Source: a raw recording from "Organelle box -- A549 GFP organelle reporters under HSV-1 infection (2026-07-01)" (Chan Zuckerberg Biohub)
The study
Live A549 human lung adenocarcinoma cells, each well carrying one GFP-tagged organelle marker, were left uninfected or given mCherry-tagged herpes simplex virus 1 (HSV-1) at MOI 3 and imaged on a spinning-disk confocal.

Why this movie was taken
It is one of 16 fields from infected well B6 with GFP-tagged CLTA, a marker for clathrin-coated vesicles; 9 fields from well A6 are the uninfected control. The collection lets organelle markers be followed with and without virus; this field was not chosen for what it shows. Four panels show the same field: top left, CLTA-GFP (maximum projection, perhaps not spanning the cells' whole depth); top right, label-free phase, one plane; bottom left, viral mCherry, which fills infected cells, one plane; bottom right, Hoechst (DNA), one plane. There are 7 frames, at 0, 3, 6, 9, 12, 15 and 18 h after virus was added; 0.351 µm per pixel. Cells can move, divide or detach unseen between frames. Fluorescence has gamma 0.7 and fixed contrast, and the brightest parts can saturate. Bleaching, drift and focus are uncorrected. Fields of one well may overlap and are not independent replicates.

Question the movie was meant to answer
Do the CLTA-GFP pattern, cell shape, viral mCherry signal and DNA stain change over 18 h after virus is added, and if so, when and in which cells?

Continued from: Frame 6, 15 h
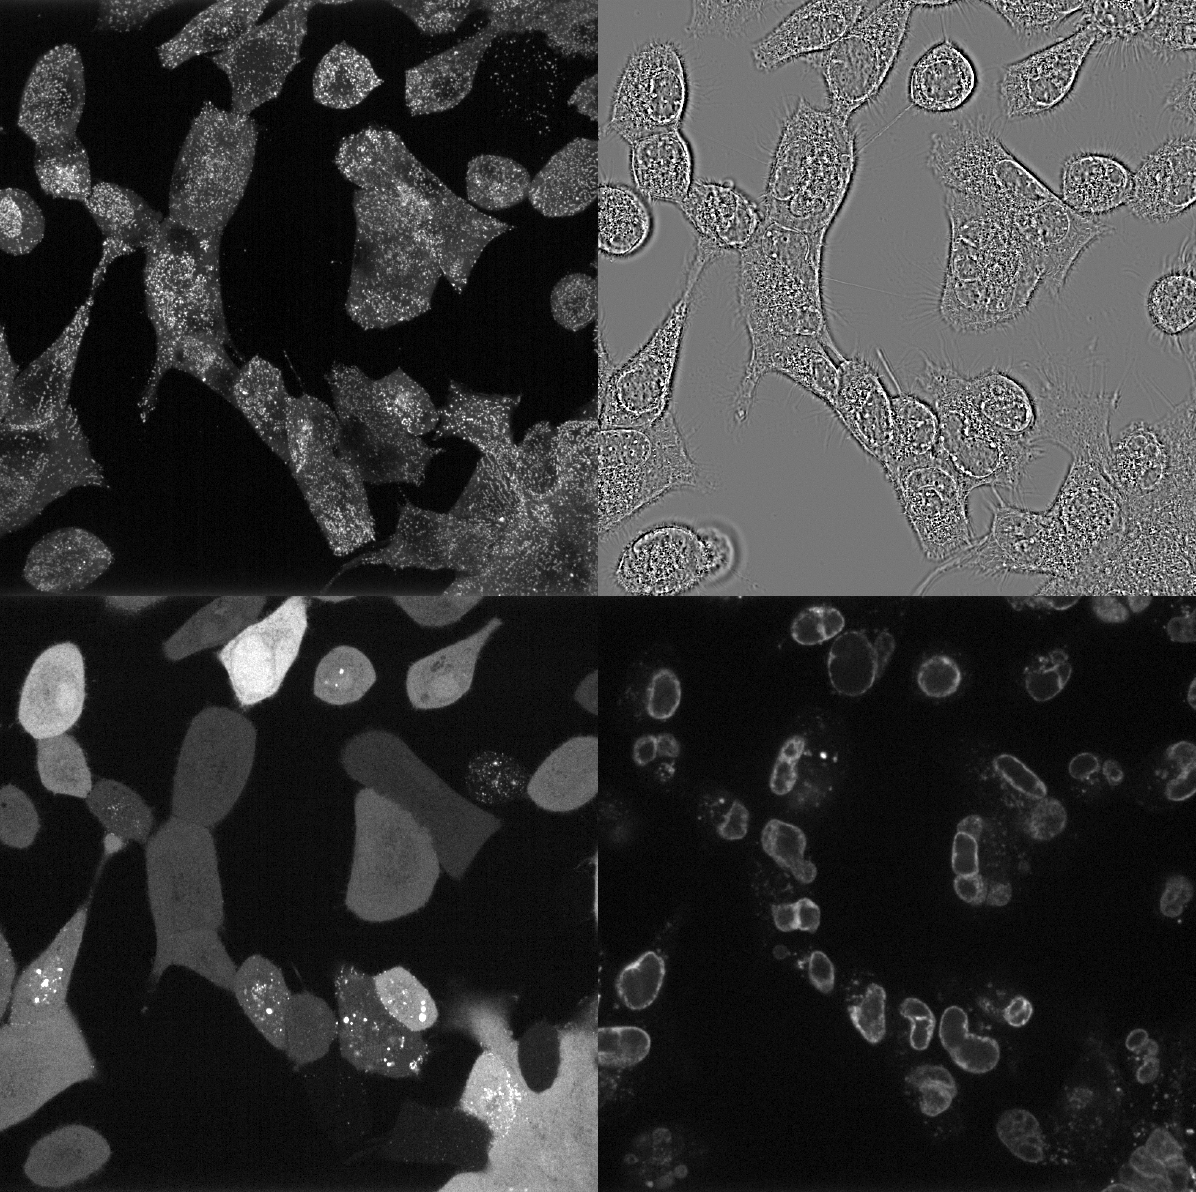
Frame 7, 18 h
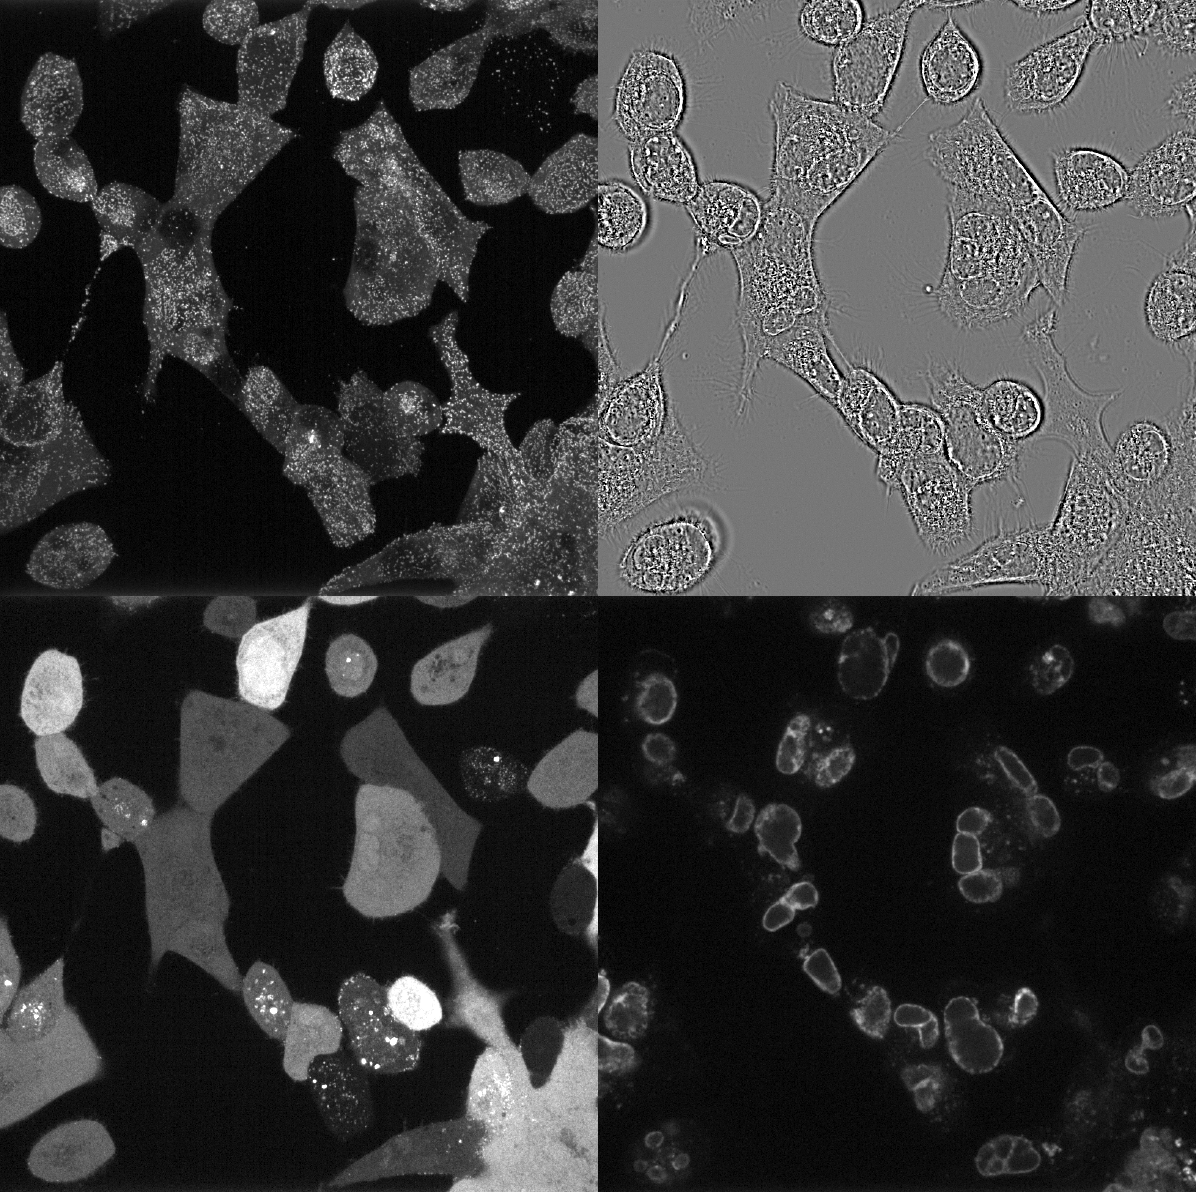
By 18 h nearly every cell makes mCherry, but infection remains unsynchronised: several early bright cells have levelled off or dimmed slightly, while others still climb. The rounded cell beside the foci-rich cell has about doubled its mCherry in 3 h, to near saturation. A cell just below that group, almost dark at 15 h, now has many puncta with little diffuse signal, so foci do not require abundant reporter. They may be viral assemblies or reporter gathered in endosomes.

Many nuclei remain hollow, and one two-lobed nucleus has enlarged, consistent with replication compartments still growing. The tapered cell has more mCherry-excluding vacuoles, perhaps swollen endosomes or late stress.

CLTA puncta persist even in strongly positive cells and along the spindly cell's thread, with compact clusters in only a few cells. Uninfected cells still hold frequent juxtanuclear clusters at this time, so time in culture alone does not explain the change. Infection thus accompanies redistribution of coats rather than their wholesale loss, although the changed cell shapes may contribute. The blebbing cell survives only as a smaller out-of-focus remnant against its neighbour, without visible CLTA or mCherry, so it has probably died; most infected cells remain attached.

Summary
Clathrin coats shape vesicles at the plasma membrane, trans-Golgi network and endosomes. At 0 h these flat cells had scattered CLTA puncta, and many also had dense juxtanuclear clusters. At 3 h there was still no detectable viral mCherry. By 6 h much of the sheet had retracted, and one CLTA-rich cell, already rounded at 3 h, made faint mCherry and had chromatin pushed into a rim. About six cells were clearly positive at 9 h, most by 12 h and nearly all by 18 h, at very different levels. Chromatin rims spread over the same period, as expected when HSV-1 replication compartments fill the nucleus and displace host DNA (PMC6832731). By 12 h CLTA was mainly scattered puncta with few clusters, and it stayed so through 18 h. Some cells respread after 12 h, one blebbing cell shrank to a remnant and most remained attached. Uninfected cells instead spread, kept their clusters and went on dividing. The infected cells therefore kept their coats, probably on redistributed membranes, while making viral protein for hours.

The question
Largely answered. All four features change. mCherry is clear at 6 h in one cell and barely detectable in at least two more, clear in about six by 9 h and in most by 12 h. Chromatin rims start in that first cell at 6 h, reach about five cells at 9 h, two of them with only faint mCherry, and become common by 12–15 h. Retraction begins by 6 h, mostly in cells without detectable mCherry, and breaks up the sheet by 9 h; cell cover falls from about 83% to under 50%. Juxtanuclear CLTA clusters are frequent at 0 h, persist in many cells at 6 h and are scarce from 12 h, while puncta persist. Two uninfected fields show no mCherry, no rims in the nuclei examined, rising cell cover and lasting clusters, and a second infected field repeats the mCherry rise, retraction and cluster loss. This ties the changes to the infected well, but with one well each. Loss of clusters may still be partly due to changed cell shape. No mitotic figure is seen after 6 h here, whereas uninfected cells are dividing at 15–18 h. The 3 h intervals limit ordering and cell tracking.

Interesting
1. Chromatin rims do not follow mCherry level: at 9 h two faint cells already have Hoechst-poor spaces, and at 15–18 h dim cells have hollow nuclei like those of bright ones. Reporter output may depend on dose or host translation rather than infection stage. I am fairly confident of the mismatch but not of its cause. Test by staining ICP8 and counting viral genomes in the same cells.

2. Some cells hold bright mCherry foci with little diffuse signal, including one almost dark at 15 h. The foci could be viral assemblies, reporter aggregates or material taken up from neighbours into endosomes or lysosomes. The pattern is clear; its identity is unknown. Test with capsid and LAMP1 markers, or replication inhibitors.

3. A patch of CLTA puncta stays near the upper edge from 12 to 18 h where a cell retracted, thinning slowly. These may be long-lived coats or plaques on membrane left attached to the substrate; flat clathrin lattices are known to sit at integrin αvβ5 adhesions (PMC10225744). Confidence is moderate: the nucleus and diffuse CLTA haze have left, but a very thin cell could remain. Test with a membrane dye, integrin β5 staining and TIRF, with and without virus.

